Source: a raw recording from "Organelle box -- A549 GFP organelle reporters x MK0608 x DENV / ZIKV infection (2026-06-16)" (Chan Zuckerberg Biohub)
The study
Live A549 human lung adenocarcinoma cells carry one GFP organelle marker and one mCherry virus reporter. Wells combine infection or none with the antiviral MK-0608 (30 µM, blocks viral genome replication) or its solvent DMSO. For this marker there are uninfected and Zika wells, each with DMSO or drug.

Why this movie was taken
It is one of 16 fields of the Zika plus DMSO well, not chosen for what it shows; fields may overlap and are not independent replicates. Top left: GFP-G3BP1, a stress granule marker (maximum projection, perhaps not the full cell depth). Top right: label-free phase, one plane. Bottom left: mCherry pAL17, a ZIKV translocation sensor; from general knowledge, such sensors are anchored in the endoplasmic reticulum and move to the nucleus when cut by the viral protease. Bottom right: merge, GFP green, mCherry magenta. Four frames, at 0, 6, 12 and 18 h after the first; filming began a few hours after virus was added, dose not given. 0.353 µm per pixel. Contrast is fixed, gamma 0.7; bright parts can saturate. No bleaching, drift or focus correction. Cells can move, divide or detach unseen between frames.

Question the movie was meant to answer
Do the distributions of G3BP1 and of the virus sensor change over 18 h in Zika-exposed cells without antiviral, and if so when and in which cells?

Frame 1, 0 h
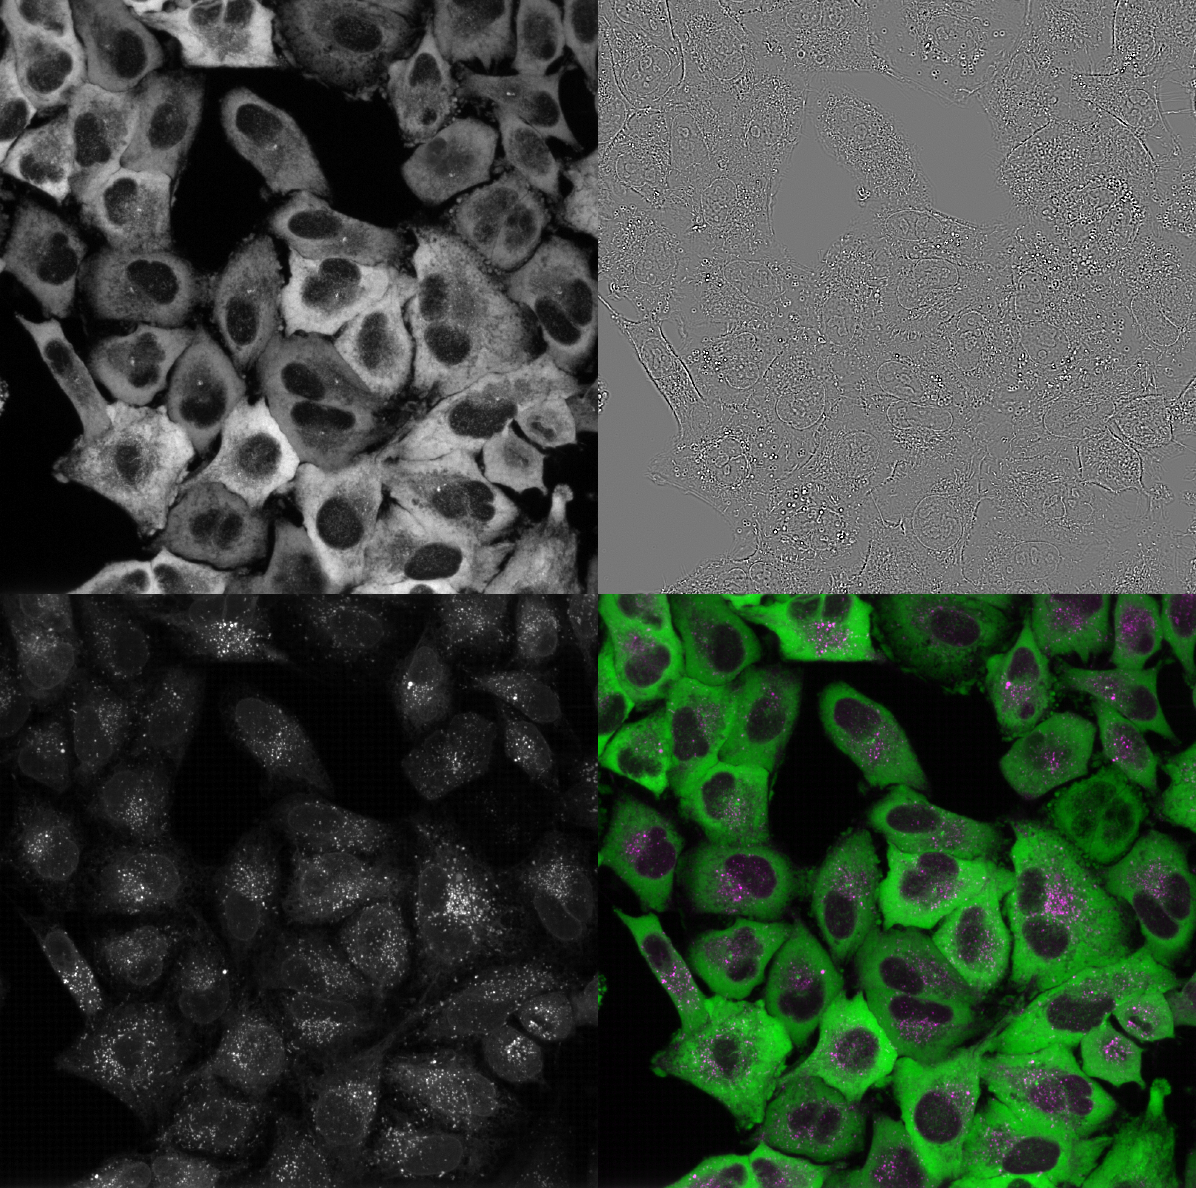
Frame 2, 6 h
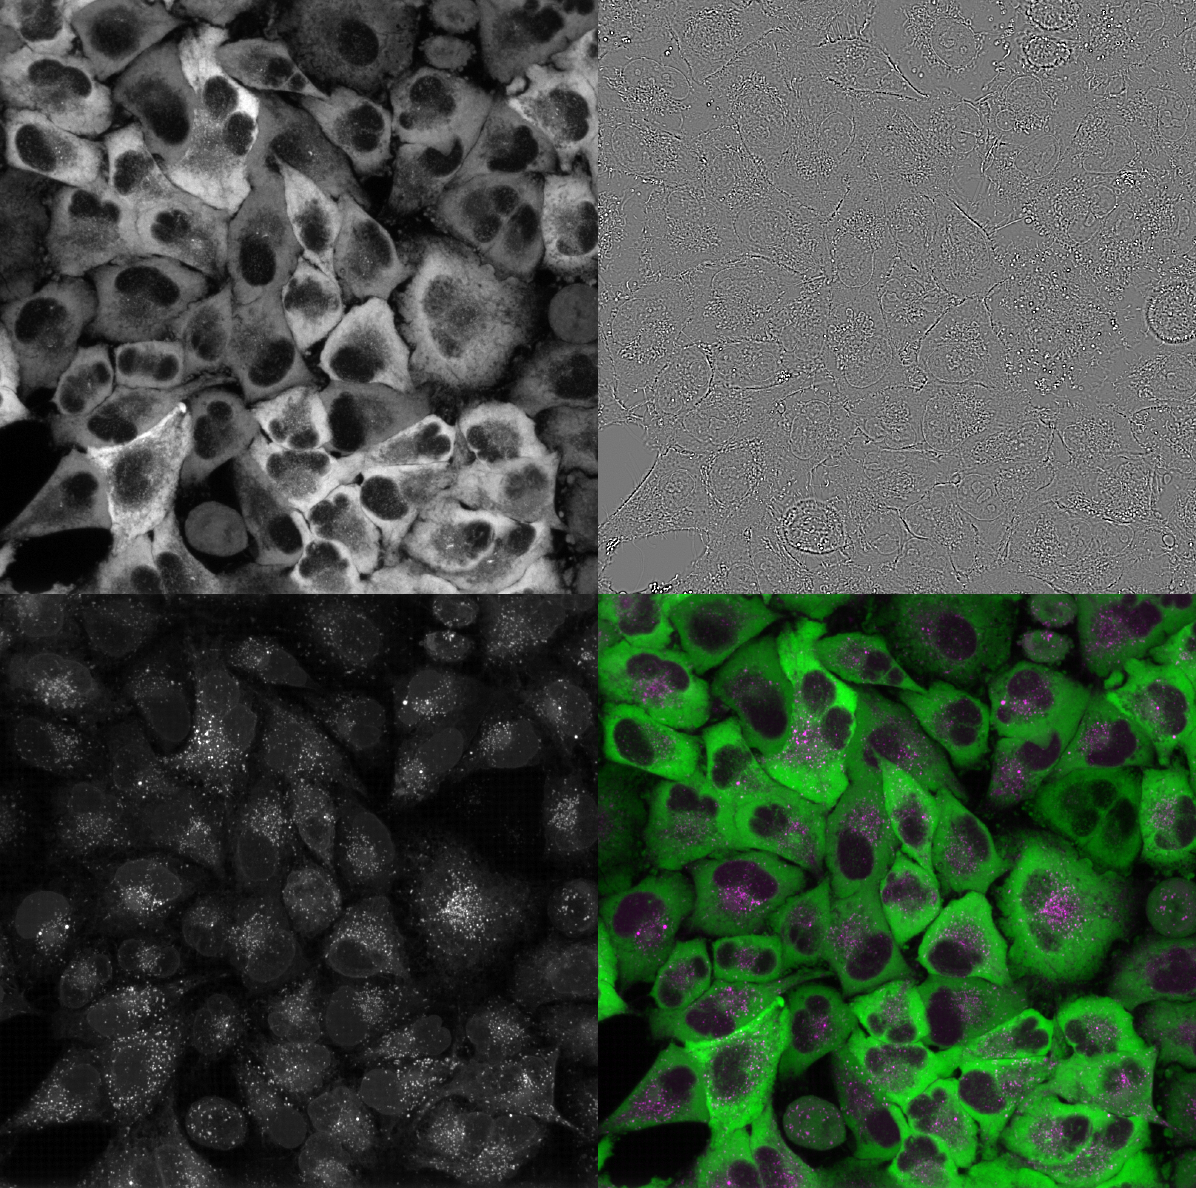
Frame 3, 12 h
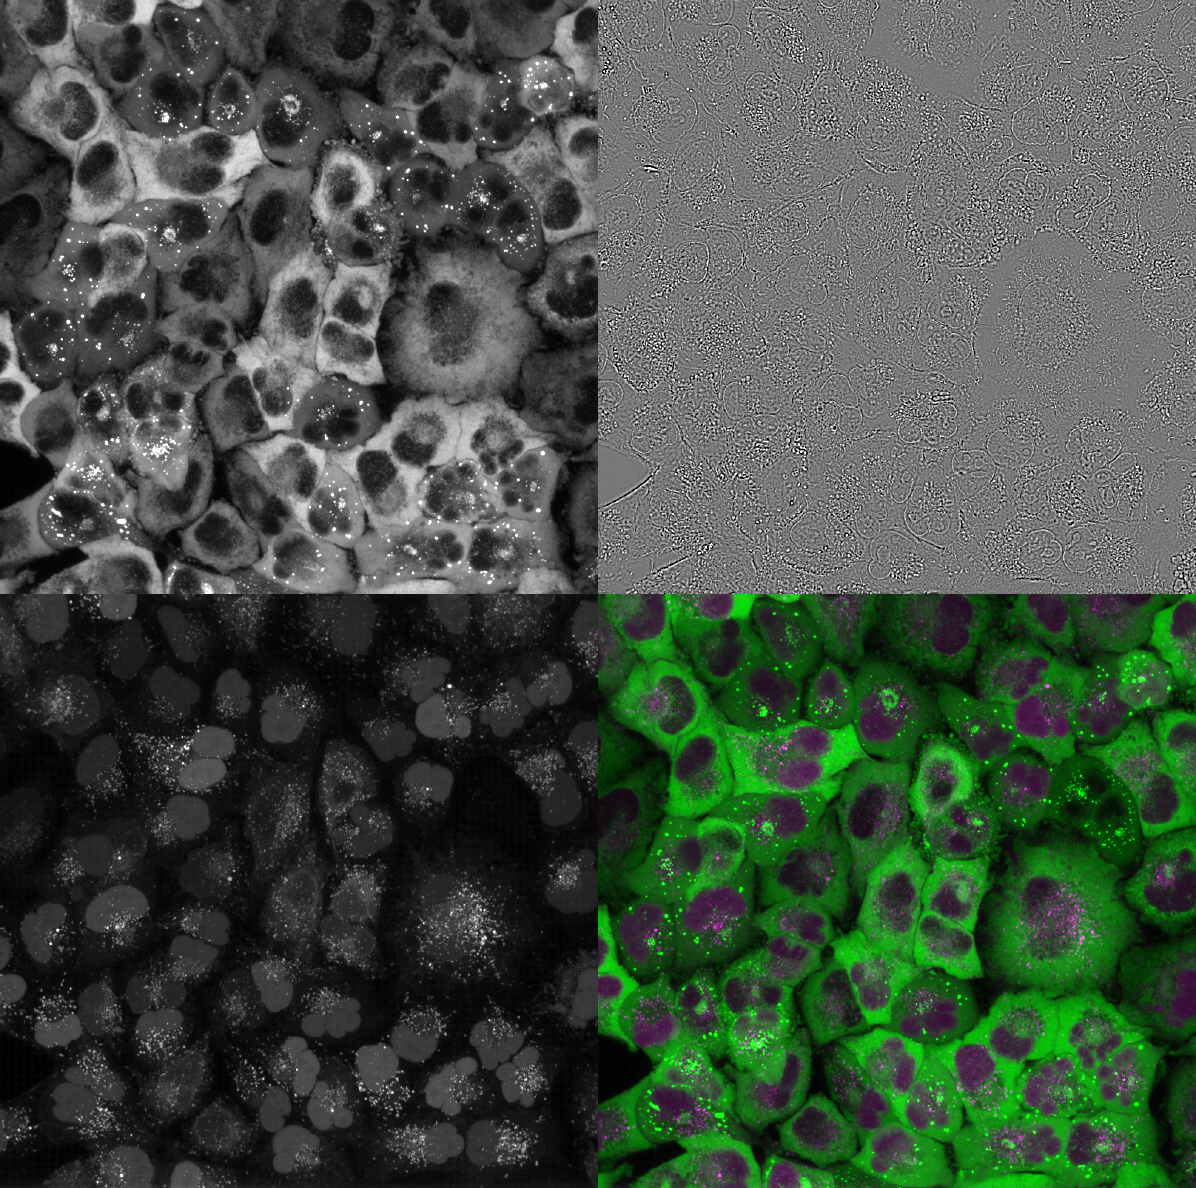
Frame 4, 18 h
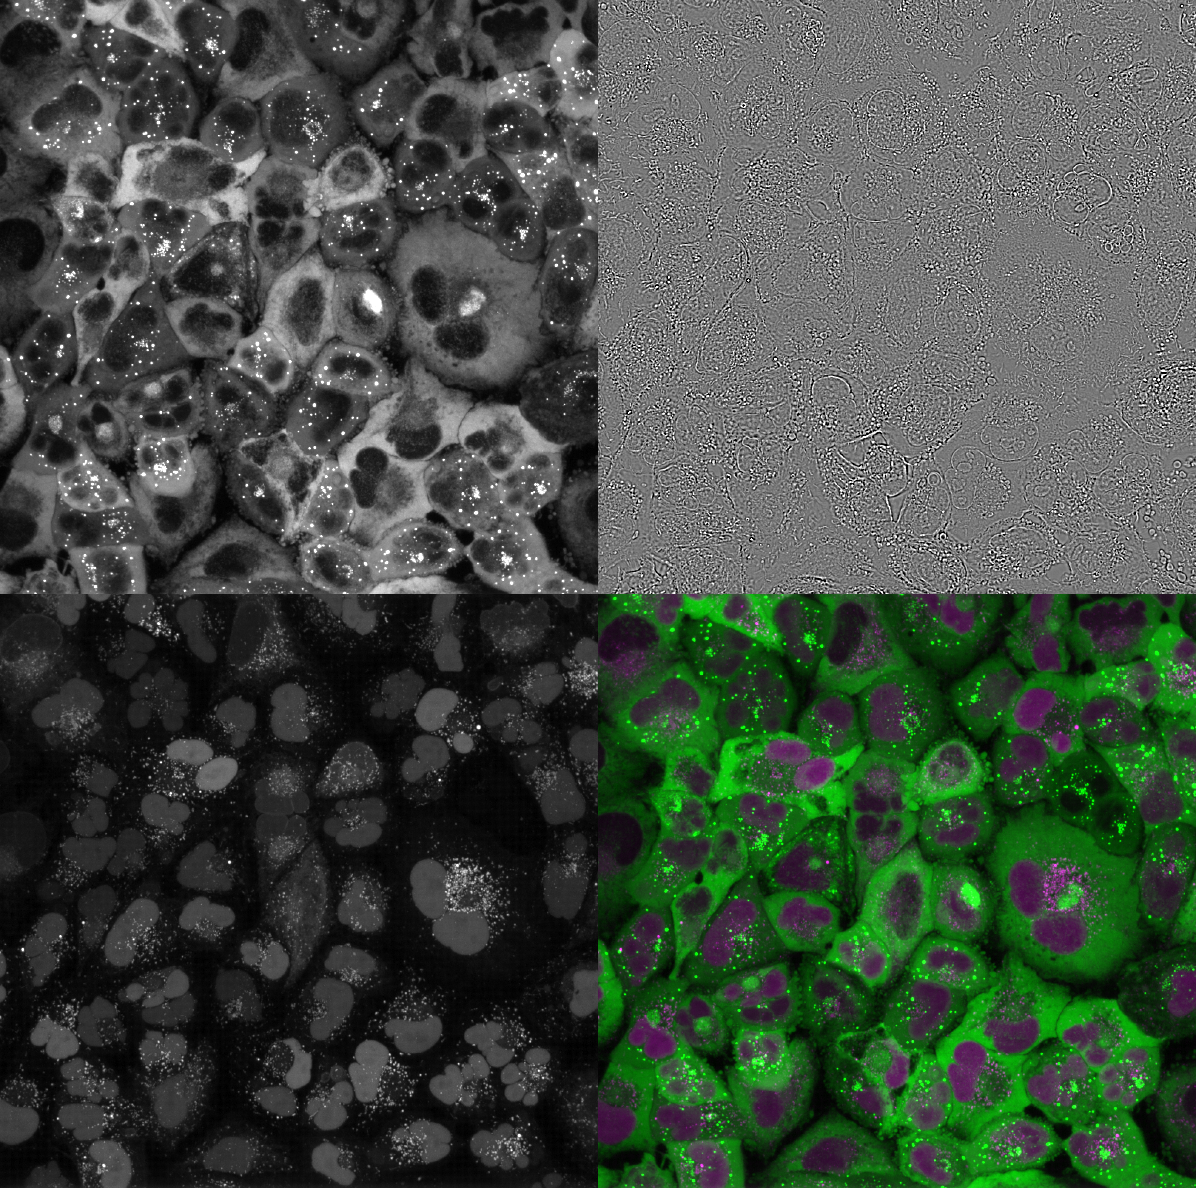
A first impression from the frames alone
Two adjacent cells hold single compact juxtanuclear G3BP1 masses instead of scattered granules. At 18 h each of these cells holds one dense G3BP1 mass against its nucleus and few or no scattered granules, while most other responding cells hold many small granules. In the large cell the mass lies between the two nuclei, in a pocket within the perinuclear sensor puncta. Classical stress granules and RNase L bodies are usually multiple and dispersed, so one mass suggests another assembly: G3BP1 recruited to a Zika replication compartment, fused granules, or an aggregate at the centrosome. At 12 h a small cell at about the same place has a pale rounded juxtanuclear G3BP1 patch that could be a precursor, but cell identity over 6 h is unproven. That only two clear examples exist, and that they touch, could be chance or shared lineage.

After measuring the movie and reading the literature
G3BP1 gathers beside the nucleus in Zika-exposed cells
By 18 hours in one Zika-exposed well, at least fourteen cells in four fields hold a compact body of the stress-granule protein G3BP1 beside the nucleus, including the two neighbours first noticed; it may mark where the virus replicates, but this was not tested.

No marker of virus, centrosome or aggresome was imaged, so what these bodies are is untested. What is seen is solid for two cells. At 18 h two touching cells each carry one dense G3BP1 body against the nucleus. The large binucleate cell's is unsaturated, about 40 µm² and five times brighter than its surroundings; its neighbour's is as large, brighter and half saturated. The large cell can be followed from 0 h and has no body until 18 h. The smaller cell may have a pale precursor at 12 h, but identity over the gap is unproven.

The first reader knew only two examples. I picked 14 by eye: 8 in this field and 6 in three sister fields of the same well, most dimmer. I saw none in one uninfected and one MK-0608-treated field in any frame. This is one well per condition and an unblinded count; automatic detectors had too many false hits, and one did not separate infected from control fields. Adjacency of the original two needs no special cause. The body is not a strict alternative to granules: 9 of 14 cells have four or fewer nearby granules, 5 have 9-22.

The sensor pocket did not survive a control. Moving the outline of each mass to nearby positions gave as few puncta in 7% of shifts in the large cell, and no cell reached 5%. Nuclear sensor does suggest infection: 9 of 12 measurable mass cells exceed the uninfected 90th percentile.

The best explanation, at about 50%, is G3BP1 at the Zika replication compartment. The virus builds one compartment beside an indented nucleus, and in A549 its vesicles cluster at the centrosome with aggresome features. The nearest paper finds G3BP1 with dsRNA and in replication complexes in fixed Huh7 cells. Against this, G3BP1 was reported not to enrich at Zika replication organelles in A549 lacking RNase L, and all 14 bodies are smaller than published main compartments. An aggresome holding G3BP1 is a close rival. Fused granules are less likely because bodies are smoother and larger than granule clusters, but the examples were chosen by eye. Maximum projection could merge structures at different depths; this is unlikely in the flat large cell and open for the dim bodies.

New here is only a live A549 example of a known relocation, beside neighbours with granules. dsRNA, NS3, gamma-tubulin and vimentin staining with G3BP1, in z-stacks, would decide the identity.

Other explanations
1. Aggresome-like aggregate at the centrosome with G3BP1 as cargo: about 22%; it may be the same place as the leading view. For: ZIKV-infected A549 cells form vimentin-caged aggresome-like clusters at the MTOC (PMC13288479); the brightest mass is very dense. Against: the excerpts read report G3BP1 only as stress granules, in WNV-infected cells. Untested here.

2. Fused or packed stress granules or RNase L bodies: about 15%. For: many cells have a juxtanuclear granule cluster or ring (x291 y104 at 12 h), C6_2 x343 y425 looks like fused granules, and 5 of 14 mass cells also have 9-22 granules. Against: pixel variation is lower in 13 of 14 bodies (CV 0.14-0.23; the other 0.35) than in 7 of 8 granule clusters (0.25-0.40; the other 0.18); areas 12-41 against 7-17 µm². Examples were chosen by eye, so this separation is partly built in, and saturation lowers CV.

3. Artefact: about 8%. Maximum projection could stack thick or folded cytoplasm, or merge granules at different depths, into one body; no z-stack is available to exclude this. Against for the large cell: flat, unsaturated, fivefold contrast. Weaker for the dim bodies and for cells that bleb (C6_2 x444 y467). Saturation hides the internal structure of the small-cell mass. Reduction in size could blur close granules.

4. Other: about 5%. Adjacency of the two cells: chance or similar infection timing suffices.

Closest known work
Nearest: PMC6613768 (opened, excerpts): ZIKV-infected Huh7, fixed; strong G3BP1-dsRNA colocalisation, some with NS5; G3BP1 in isolated replication complexes. Same: G3BP1 relocates in ZIKV infection. Differs: cell line, fixed. Left as new: live appearance within 6 h of one compact body in an A549 cell, beside neighbours with granules.

PMC13288479 (opened, excerpts): ZIKV/WNV vesicles cluster at the MTOC in A549 with aggresome features. Same cells, virus, position. Differs: G3BP1 reported as stress granules in ~30% of WNV cells; no mention of G3BP1 in the cluster in passages returned.

PMC10830107 (opened, excerpts): A549 RL-KO, 24 h; 10% of ZIKV cells with stress granules, G3BP1 not enriched in replication organelles. Conflicts with the leading reading, though RNase L is absent.

PMC8699624 (opened, excerpts): single juxtanuclear ZIKV viroplasm, concave nucleus. Same geometry; no G3BP match.

PMC10754076 (opened, excerpts): live ER imaging of perinuclear main compartments, 50-300 µm²; no G3BP1 in passages returned.

PMC13517270 (opened, excerpts): NS3-driven compartment-like structure near the centrosome.

PMC5531678 (opened, excerpts): ZIKV gathers TIAR in perinuclear foci in Vero; cites JEV capsid/Caprin-1 holding G3BP1 perinuclearly.

PMC12282152 (abstract only): an arterivirus recruits G3BP1 to replication sites.

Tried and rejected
Sensor pockets: an inside/ring ratio (0.52-1.71 over 14 cells) first suggested them, but the ring includes nuclear sensor; the puncta-only shift test found none at 5% (lowest 7%, the large cell; C6_13 x398 y197 has more puncta inside than all 283 shifts). Pocket claim withdrawn except as a visual impression in one cell.

Automatic blob detectors had too many false hits: the montages show cytoplasm pinched between nuclei, including in the uninfected field. Closed-contour blobs of 100 px or more at 18 h: 24, 23, 33, 33 in Zika+DMSO, 20 uninfected, 30 with drug, so it does not separate conditions. Local contrast >1.5 at 18 h: 17, 21, 22, 20 against 4 and 11, but it mixes masses, granule clusters and false hits. Hence 14 is an unblinded count by eye, with no infected-cell denominator; GFP-dark nucleus-like regions number 87-118 per Zika+DMSO field and overcount cells. Phase (one plane) showed no distinct body in either cell.

